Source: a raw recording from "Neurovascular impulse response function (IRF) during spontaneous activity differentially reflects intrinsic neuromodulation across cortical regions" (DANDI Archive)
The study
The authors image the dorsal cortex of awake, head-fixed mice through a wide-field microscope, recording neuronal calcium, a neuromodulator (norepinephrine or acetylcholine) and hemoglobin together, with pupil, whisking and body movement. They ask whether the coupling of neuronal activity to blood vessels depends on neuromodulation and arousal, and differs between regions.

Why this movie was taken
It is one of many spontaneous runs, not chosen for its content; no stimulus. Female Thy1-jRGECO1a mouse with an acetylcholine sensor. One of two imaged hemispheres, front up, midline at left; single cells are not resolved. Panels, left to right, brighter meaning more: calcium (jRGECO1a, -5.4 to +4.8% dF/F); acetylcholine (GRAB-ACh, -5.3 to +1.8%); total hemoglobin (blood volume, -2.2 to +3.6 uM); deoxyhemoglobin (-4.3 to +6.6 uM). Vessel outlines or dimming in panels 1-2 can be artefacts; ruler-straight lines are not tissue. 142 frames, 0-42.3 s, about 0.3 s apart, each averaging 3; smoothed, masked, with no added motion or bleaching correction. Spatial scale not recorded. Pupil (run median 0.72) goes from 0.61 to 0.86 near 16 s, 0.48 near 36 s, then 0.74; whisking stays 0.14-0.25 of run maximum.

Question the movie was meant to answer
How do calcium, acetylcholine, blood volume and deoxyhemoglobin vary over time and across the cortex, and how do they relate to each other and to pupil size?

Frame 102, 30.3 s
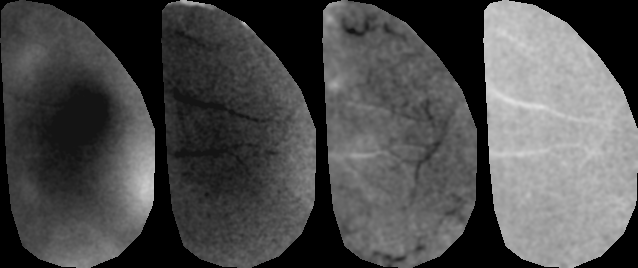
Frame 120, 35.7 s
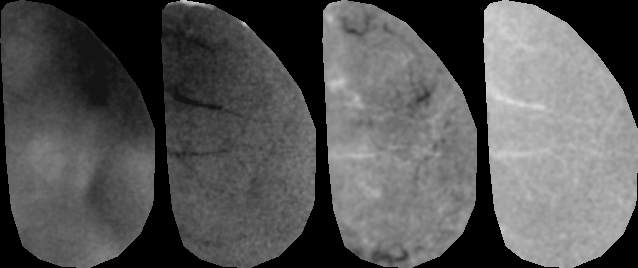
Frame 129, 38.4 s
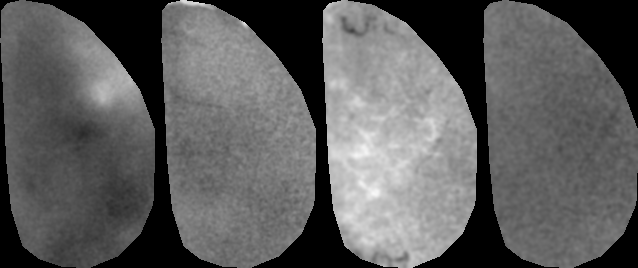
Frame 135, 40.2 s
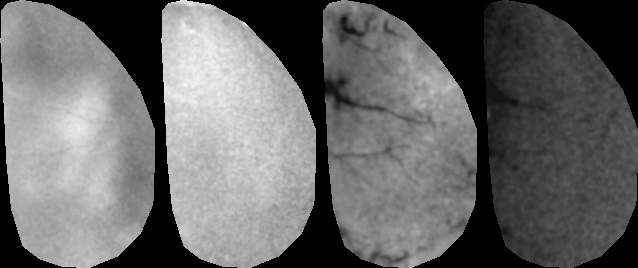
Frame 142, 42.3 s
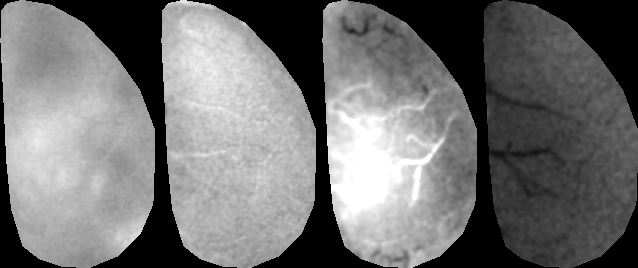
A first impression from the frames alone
Cortex becomes oxygen-rich before its arteries visibly fill, at the peak of neuronal firing. Seen: deoxyhemoglobin falls to about its lowest level of the movie by 40.2-40.8 s, while calcium rises to its maximum, blood volume is only middling and arteries have not yet filled (about 41.1 s). The oblique lateral vessel also shows a deoxyhemoglobin deficit at 40.8 s, and anterior cortex clears although its volume does not rise. Known: local hyperaemia normally lowers deoxyhemoglobin as inflow arrives, and earlier work in awake mice (PMC6893036, cited in the notes) links breathing to oxygen in pial arteries. Inference: faster breathing at an arousal or movement onset may raise arterial oxygen before dilation, so the usual deoxyhemoglobin drop would not be purely neurovascular here. Faster flow without a volume change, or expulsion of venous blood, could also do it.

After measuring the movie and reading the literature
Oxygen-poor blood drops before volume rises, sometimes
In two of six bursts of brain activity examined, in two mice, oxygen-poor blood dropped before local blood volume rose while large veins near the midline briefly emptied; the cause was not measured, and both parts resemble published effects of movement and breathing.

Untested first: breathing, arterial oxygen, blood flow and axial motion were not measured, so the proposed cause cannot be judged. The ordering itself is clear in only 2 of 6 calcium surges, partial in 1, and reversed (volume first) in 3.

What is seen. As the pupil recovers near the end of the clip, medial cortex becomes strongly active. Between 39.9 and 40.5 s calcium climbs from -0.66 to +2.28%, deoxyhemoglobin falls from -1.04 to -2.97 uM and mean volume dips, rising only from 40.8 s. At the same time the midline sinus and bridging veins lose blood (sinus +1.17 to -1.87 uM, earlier minimum -0.41), with no in-plane shift above 0.22 px. Volume loss fades away from the midline, yet lateral cortex still loses 1.6 uM deoxyhemoglobin at constant volume. A second mouse, rec_16123969, shows the same sequence at 11.2-11.6 s.

What speaks against the stronger reading. About two thirds of the fall happened before 39.9 s, mostly with rising volume. Arterial signal was already creeping up. The oblique vessel's deficit is equally large at 15.3 s without a surge. Falls without a volume rise are common in the run (20 of 51 overlapping windows). A volume-plus-calcium model misses by -2.3 uM, just outside its cross-validated range, while calcium history alone misses by only -0.5. The deoxyhemoglobin change resembles the acetylcholine map (r -0.64), though not the calcium map (r -0.23), so imperfect optical separation remains possible.

Mechanism. Venous emptying accounts for the medial excess; its own cause is inferred. The lateral part sits on a ~0.2 Hz rhythm and may be delayed washout, faster flow or more arterial oxygen. The vessel on the arterial ridge leads the hemisphere by 0.2 s and veins lag by 0.10-0.15 s, but that is one movie, below the frame interval, and a small dilation signal could mimic it.

Print. Early draining-vein emptying at locomotion onset (PMC11931294) and oxygenation rising without dilation, with arterial oxygen following breathing (PMC6893036), are published. The record mentions neither and the source paper was not found. What remains new is one event in each of two mice with calcium and acetylcholine mapped alongside. It is a reminder, not a discovery: deoxyhemoglobin at arousal onset need not follow volume. Movement traces over full runs, respiration and speckle flow would decide it.

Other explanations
A. Breathing raises arterial oxygen (first reader), ~25% as a substantial contributor.
For: near-uniform HbR-HbO swap; HbR contrast of the vessel on the arterial ridge leads global HbR by ~0.2 s and veins lag 0.10-0.15 s, in both halves of this one movie.
Against: no respiration or pO2; the lead is below the 0.3 s frame and could come from a small admixture of HbT, which leads HbR by 0.6 s (this admixture was not tested); lead not checked in other movies; vessel deficit equal without a surge; in rec_16123969 HbR falls in the same 0.2 s frames as Ca rises.

B. Faster flow or washout, ~45% as main non-venous part.
For: HbR lags HbT all run; earlier HbT rise; arterial HbT already creeping up at 39.6-40.5 s.
Against: HbT history alone predicts rising HbR (residual -4.2). Flow unmeasured.

C. Venous expulsion only, ~10%. Explains the medial excess, not the lateral -1.6 uM.

D. Optical artefact (leak, axial motion), ~20%.
Against Ca leak: HbR and Ca maps differ (spatial r -0.23; lateral strip with dCa 1.14 has dHbR -1.62, strip with dCa 3.06 has -1.67), and 625 nm should not excite the sensors (inference).
For: HbR follows the ACh map (spatial r -0.64); ACh-HbR correlation peaks at or near zero lag in most movies; vein shadows in ACh show imperfect correction; PMC10592480 warns of movement-related errors at the midline; axial motion untested.

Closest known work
Nearest: PMC11931294 (opened), Eyre 2025. Same: early HbT decrease in large draining veins at locomotion onset, before cortical HbT rises; pressure suggested as a cause. Differs: no neural recording, barrel-cortex window, HbT emphasised.

PMC6893036 (opened), Zhang 2019. Same: oxygenation rises globally at locomotion, also in frontal cortex without volume rise and with dilation blocked; arterial pO2 follows breathing. Differs: respiration and pO2 measured; no cortex-wide Ca/ACh maps.

PMC10592480 (opened): widefield jRGECO1a and hemoglobin at locomotion onset, with a midline motion caveat.
PMC11177117 (opened in part): matching optics, crosstalk bounds.
PMC4181491 (search abstract only): dural vessels constrict in locomotion.

Left as new: only that Ca and ACh maps accompany vein emptying and a volume-neutral HbR fall in one event each in two mice.

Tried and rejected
- Whole fall precedes volume rise: rejected.
- Arteries wholly unfilled: weakened; ridge HbT creeping up from 39.0-39.6 s.
- Oblique-vessel deficit specific to the event: rejected.
- General rule for Ca surges: rejected; 2 of 6 clear, 3 of 6 volume first.
- In-plane motion: <=0.22 px.
- Ca leak as sole cause: HbR map differs from Ca map; the ACh map does resemble it.
- PROCESSING: the 3-frame (0.3 s) averaging cannot order changes within a frame, so the 0.2 s artery lead is interpolated. Order at 40.2-40.8 s spans 2-3 averaged frames, and rec_16123969 shows it with 2-frame averaging. Display smoothing and 8-bit clipping make the sinus HbR loss a lower bound. The clip ends at 42.3 s, so recovery is unseen, and excerpts limit the count to a few surges. The authors' two-wavelength conversion with fixed path lengths could shift HbR/HbT balance; not testable here.
- Not run: regression of HbT admixture out of the vessel contrast; repeat of the lead in other movies.

